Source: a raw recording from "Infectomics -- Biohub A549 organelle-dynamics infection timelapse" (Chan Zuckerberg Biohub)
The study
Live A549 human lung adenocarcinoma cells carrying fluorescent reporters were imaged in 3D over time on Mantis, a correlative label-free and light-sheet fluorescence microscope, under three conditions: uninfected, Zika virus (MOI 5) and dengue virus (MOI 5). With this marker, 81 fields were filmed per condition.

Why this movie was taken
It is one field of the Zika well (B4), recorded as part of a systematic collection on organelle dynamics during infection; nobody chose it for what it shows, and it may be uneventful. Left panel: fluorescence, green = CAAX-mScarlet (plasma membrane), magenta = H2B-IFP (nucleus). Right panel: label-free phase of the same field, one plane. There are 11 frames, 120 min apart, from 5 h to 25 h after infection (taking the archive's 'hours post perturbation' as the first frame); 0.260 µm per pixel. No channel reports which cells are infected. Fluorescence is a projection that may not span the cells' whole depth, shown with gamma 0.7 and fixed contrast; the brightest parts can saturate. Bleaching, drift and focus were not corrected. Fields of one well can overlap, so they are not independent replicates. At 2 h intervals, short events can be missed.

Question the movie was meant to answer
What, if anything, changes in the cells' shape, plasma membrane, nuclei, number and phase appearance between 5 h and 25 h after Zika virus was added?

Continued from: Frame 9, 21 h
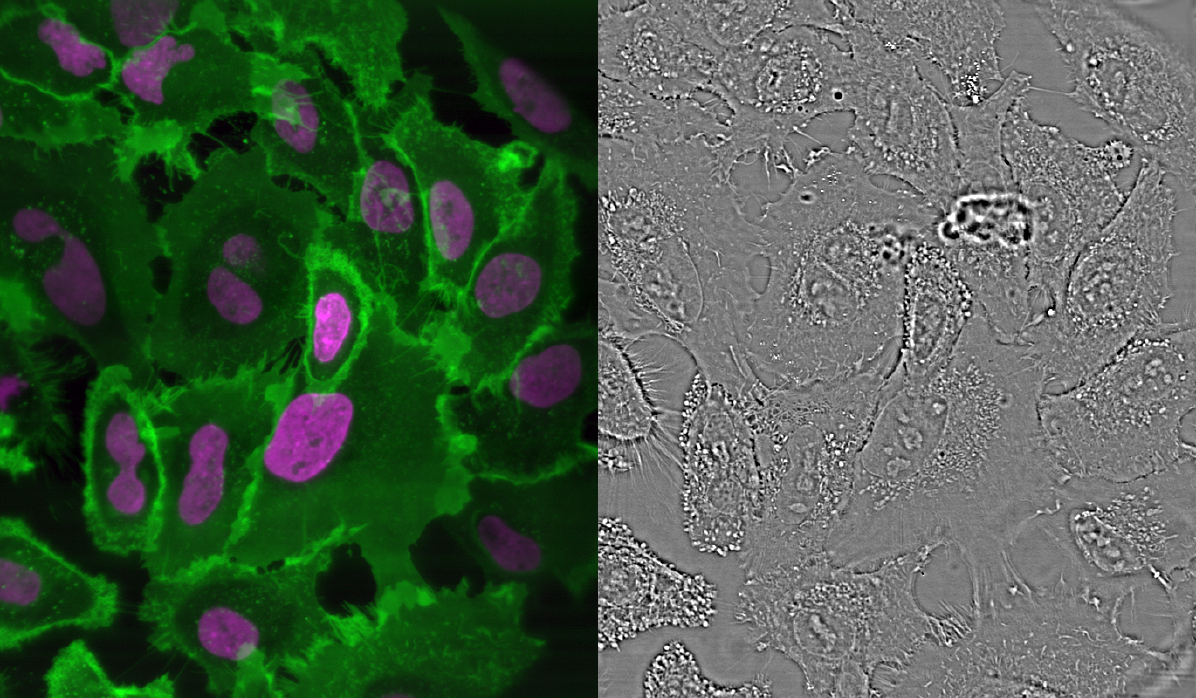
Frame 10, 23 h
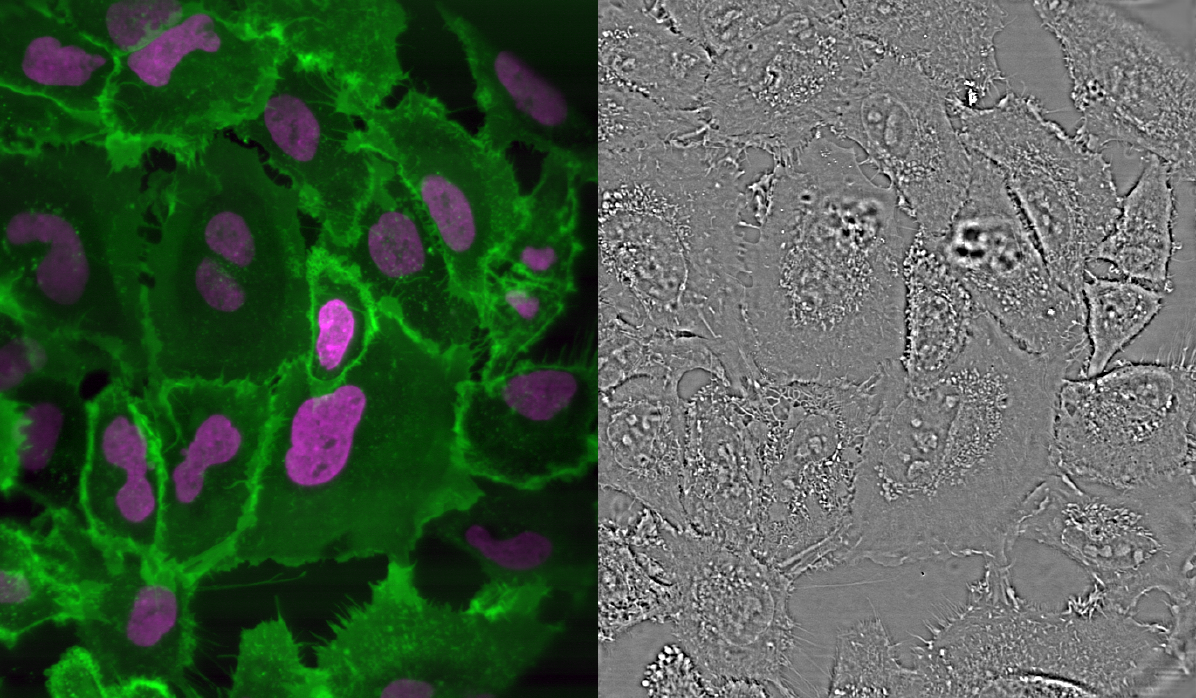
Proliferation continues late in infection: two more divisions appear to have finished. At the right, the cell with one oval nucleus has become two small, angular cells, each with a small, slightly brighter H2B nucleus, as expected of freshly re-formed chromatin; its mitosis fell between frames. Each new nucleus covers about 48 µm², against 224 µm² for the mother's. At the left margin, two interphase nuclei lie where the cell had rounded up, so that was probably mitosis, not death.

Nuclear bending is partly reversible. The left-hand nucleus has changed from nearly pinched to an open horseshoe, while the sister's waist tightens and the large nucleus indents. The kidney-nucleus cell stays bilobed but flattens, losing its vesicle-crowded rim, so its narrowing was not terminal. Shifting cytoskeletal force explains this at least as well as Zika compartments.

The dead remnant shrinks. The dark granules that have lain beside the binucleate cell since the collapse now sit over its upper nucleus, so they are more probably debris it has engulfed or carries on top than new vacuoles. The lower cell moves left, reopening a gap crossed by a thin tether.

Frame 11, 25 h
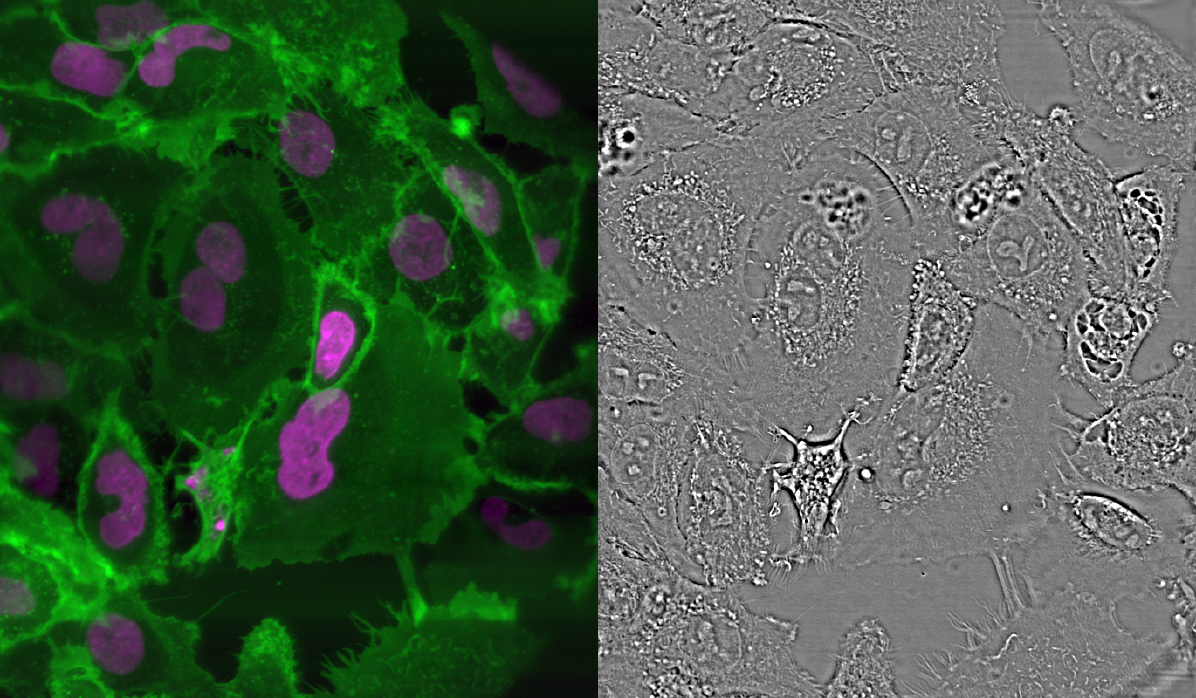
Cell damage is now clearer than at any earlier time: one cell is dying and two others are heavily vacuolated. The right-hand daughter of the mitosis that rounded up left of centre at 13 h, waisted but spread at 23 h, has shrunk into a spiky, phase-dense body held by tethers. Its H2B has broken into compact fragments, as in apoptotic karyorrhexis, and a gap opens beside its sister. The sister survives, its dumbbell nucleus relaxed into a C, so nuclear bending alone does not predict death.

Both angular daughters at the right have filled with large, closely packed vacuoles. Their nuclei remain only about 45–60 µm², whereas daughters of the earlier divisions had reached 150 µm² or more when first seen flat, so this pair has not recovered normally from mitosis. A state inherited from their mother could explain both. Vacuolation like that seen with Zika in other human cells (PMC7508361), perhaps from swollen ER, is a reasonable guess, but macropinosomes, endosomes or stress after a faulty division remain possible.

The binucleate cell's nuclei have moved away from its dark granule cluster, favouring engulfed or overlying debris. Most neighbours stay spread. Late toxicity after continued division fits Zika, but this field alone cannot prove it.

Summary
A549 cells hold a loose sheet by crawling on adhesive lamellae, rounding to divide, respreading and filling vacancies. CAAX-mScarlet shows the membrane work and H2B-IFP the chromatin. From 5 to 9 h, cells mostly migrated, opening and closing gaps. From 11 to 15 h, three cells rounded within retraction-fibre halos and divided. One of these probably failed abscission, leaving a cell whose two nuclei stayed together to 25 h. At 17 h a central cell that had carried dark debris since 5 h collapsed with fragmented chromatin; a neighbour crawled in, but the remnant persisted. From 19 to 25 h, more nuclei became notched, waisted or C-shaped, often reversibly, while two further divisions had apparently finished by 23 h. At 25 h one daughter of a 13 h mitosis shrank with fragmented chromatin, and two sister cells from a late division, their nuclei still small, filled with vacuoles. Zika-driven ER and cytoskeletal remodelling could contribute to the late changes, but ordinary turnover, lineage and mechanical strain could too.

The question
This movie answers it partly. Most cells remain spread, with CAAX still outlining ruffles and borders; the rounding at 11–13 h was mitotic. Nuclei change: mainly smooth ovals at 5 h, several bent or lobed at 21 and 25 h, although two lobed nuclei predate any likely effect. Three uninfected fields hold kidney-shaped and lobed nuclei from 5 h, so bending is not specific to Zika. Nuclei in view rise modestly, from roughly 16 to 21, counting both in the binucleate cell; migration and imaging limits confound this. In phase, one cell collapses at 17 h, and at 25 h two are heavily vacuolated and one is dying. An uninfected field also has a dying cell with fragmented chromatin at 25 h, but I saw no cell packed with such large vacuoles in the three at 25 h. H2B dims in every field, so bleaching is likely. In wild-type A549, RIG-I signalling limits Zika-induced apoptosis over days, at a much lower dose (PMC7349056), so scarce death by 25 h would not be surprising. Without infection status, and with so few fields, none of this can be assigned to Zika.

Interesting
1. Nuclei bend and partly relax: one goes from nearly pinched (21 h) to horseshoe (23 h), and a dumbbell becomes a C (25 h) in a surviving cell. Actomyosin, which distorts nuclei in cancer lines (PMC5527285), or viral compartments could press on them. The shape change is clear, the cause unknown, and uninfected cells show similar shapes. Score nuclear shape blind in all three conditions, stain for viral envelope protein, dsRNA and lamin, and perturb myosin or microtubules.

2. Both sisters at the right vacuolate by 25 h, and their nuclei stay near 50 µm², about a quarter of the mother's area. This suggests an inherited state such as infection, ER stress or mitotic damage. Vacuolation and small nuclei are clear, parentage probable (2 h gaps), inheritance a guess from one pair. Track many sister pairs with ER and viral markers, and use dextran uptake to identify macropinosomes.

3. The first dividing cell apparently became binucleate (11–25 h). Failed abscission is likely, though overlapping cells remain possible; a viral link is speculative. Image the midbody every few minutes, check borders in 3D, and compare failure rates with uninfected cells.

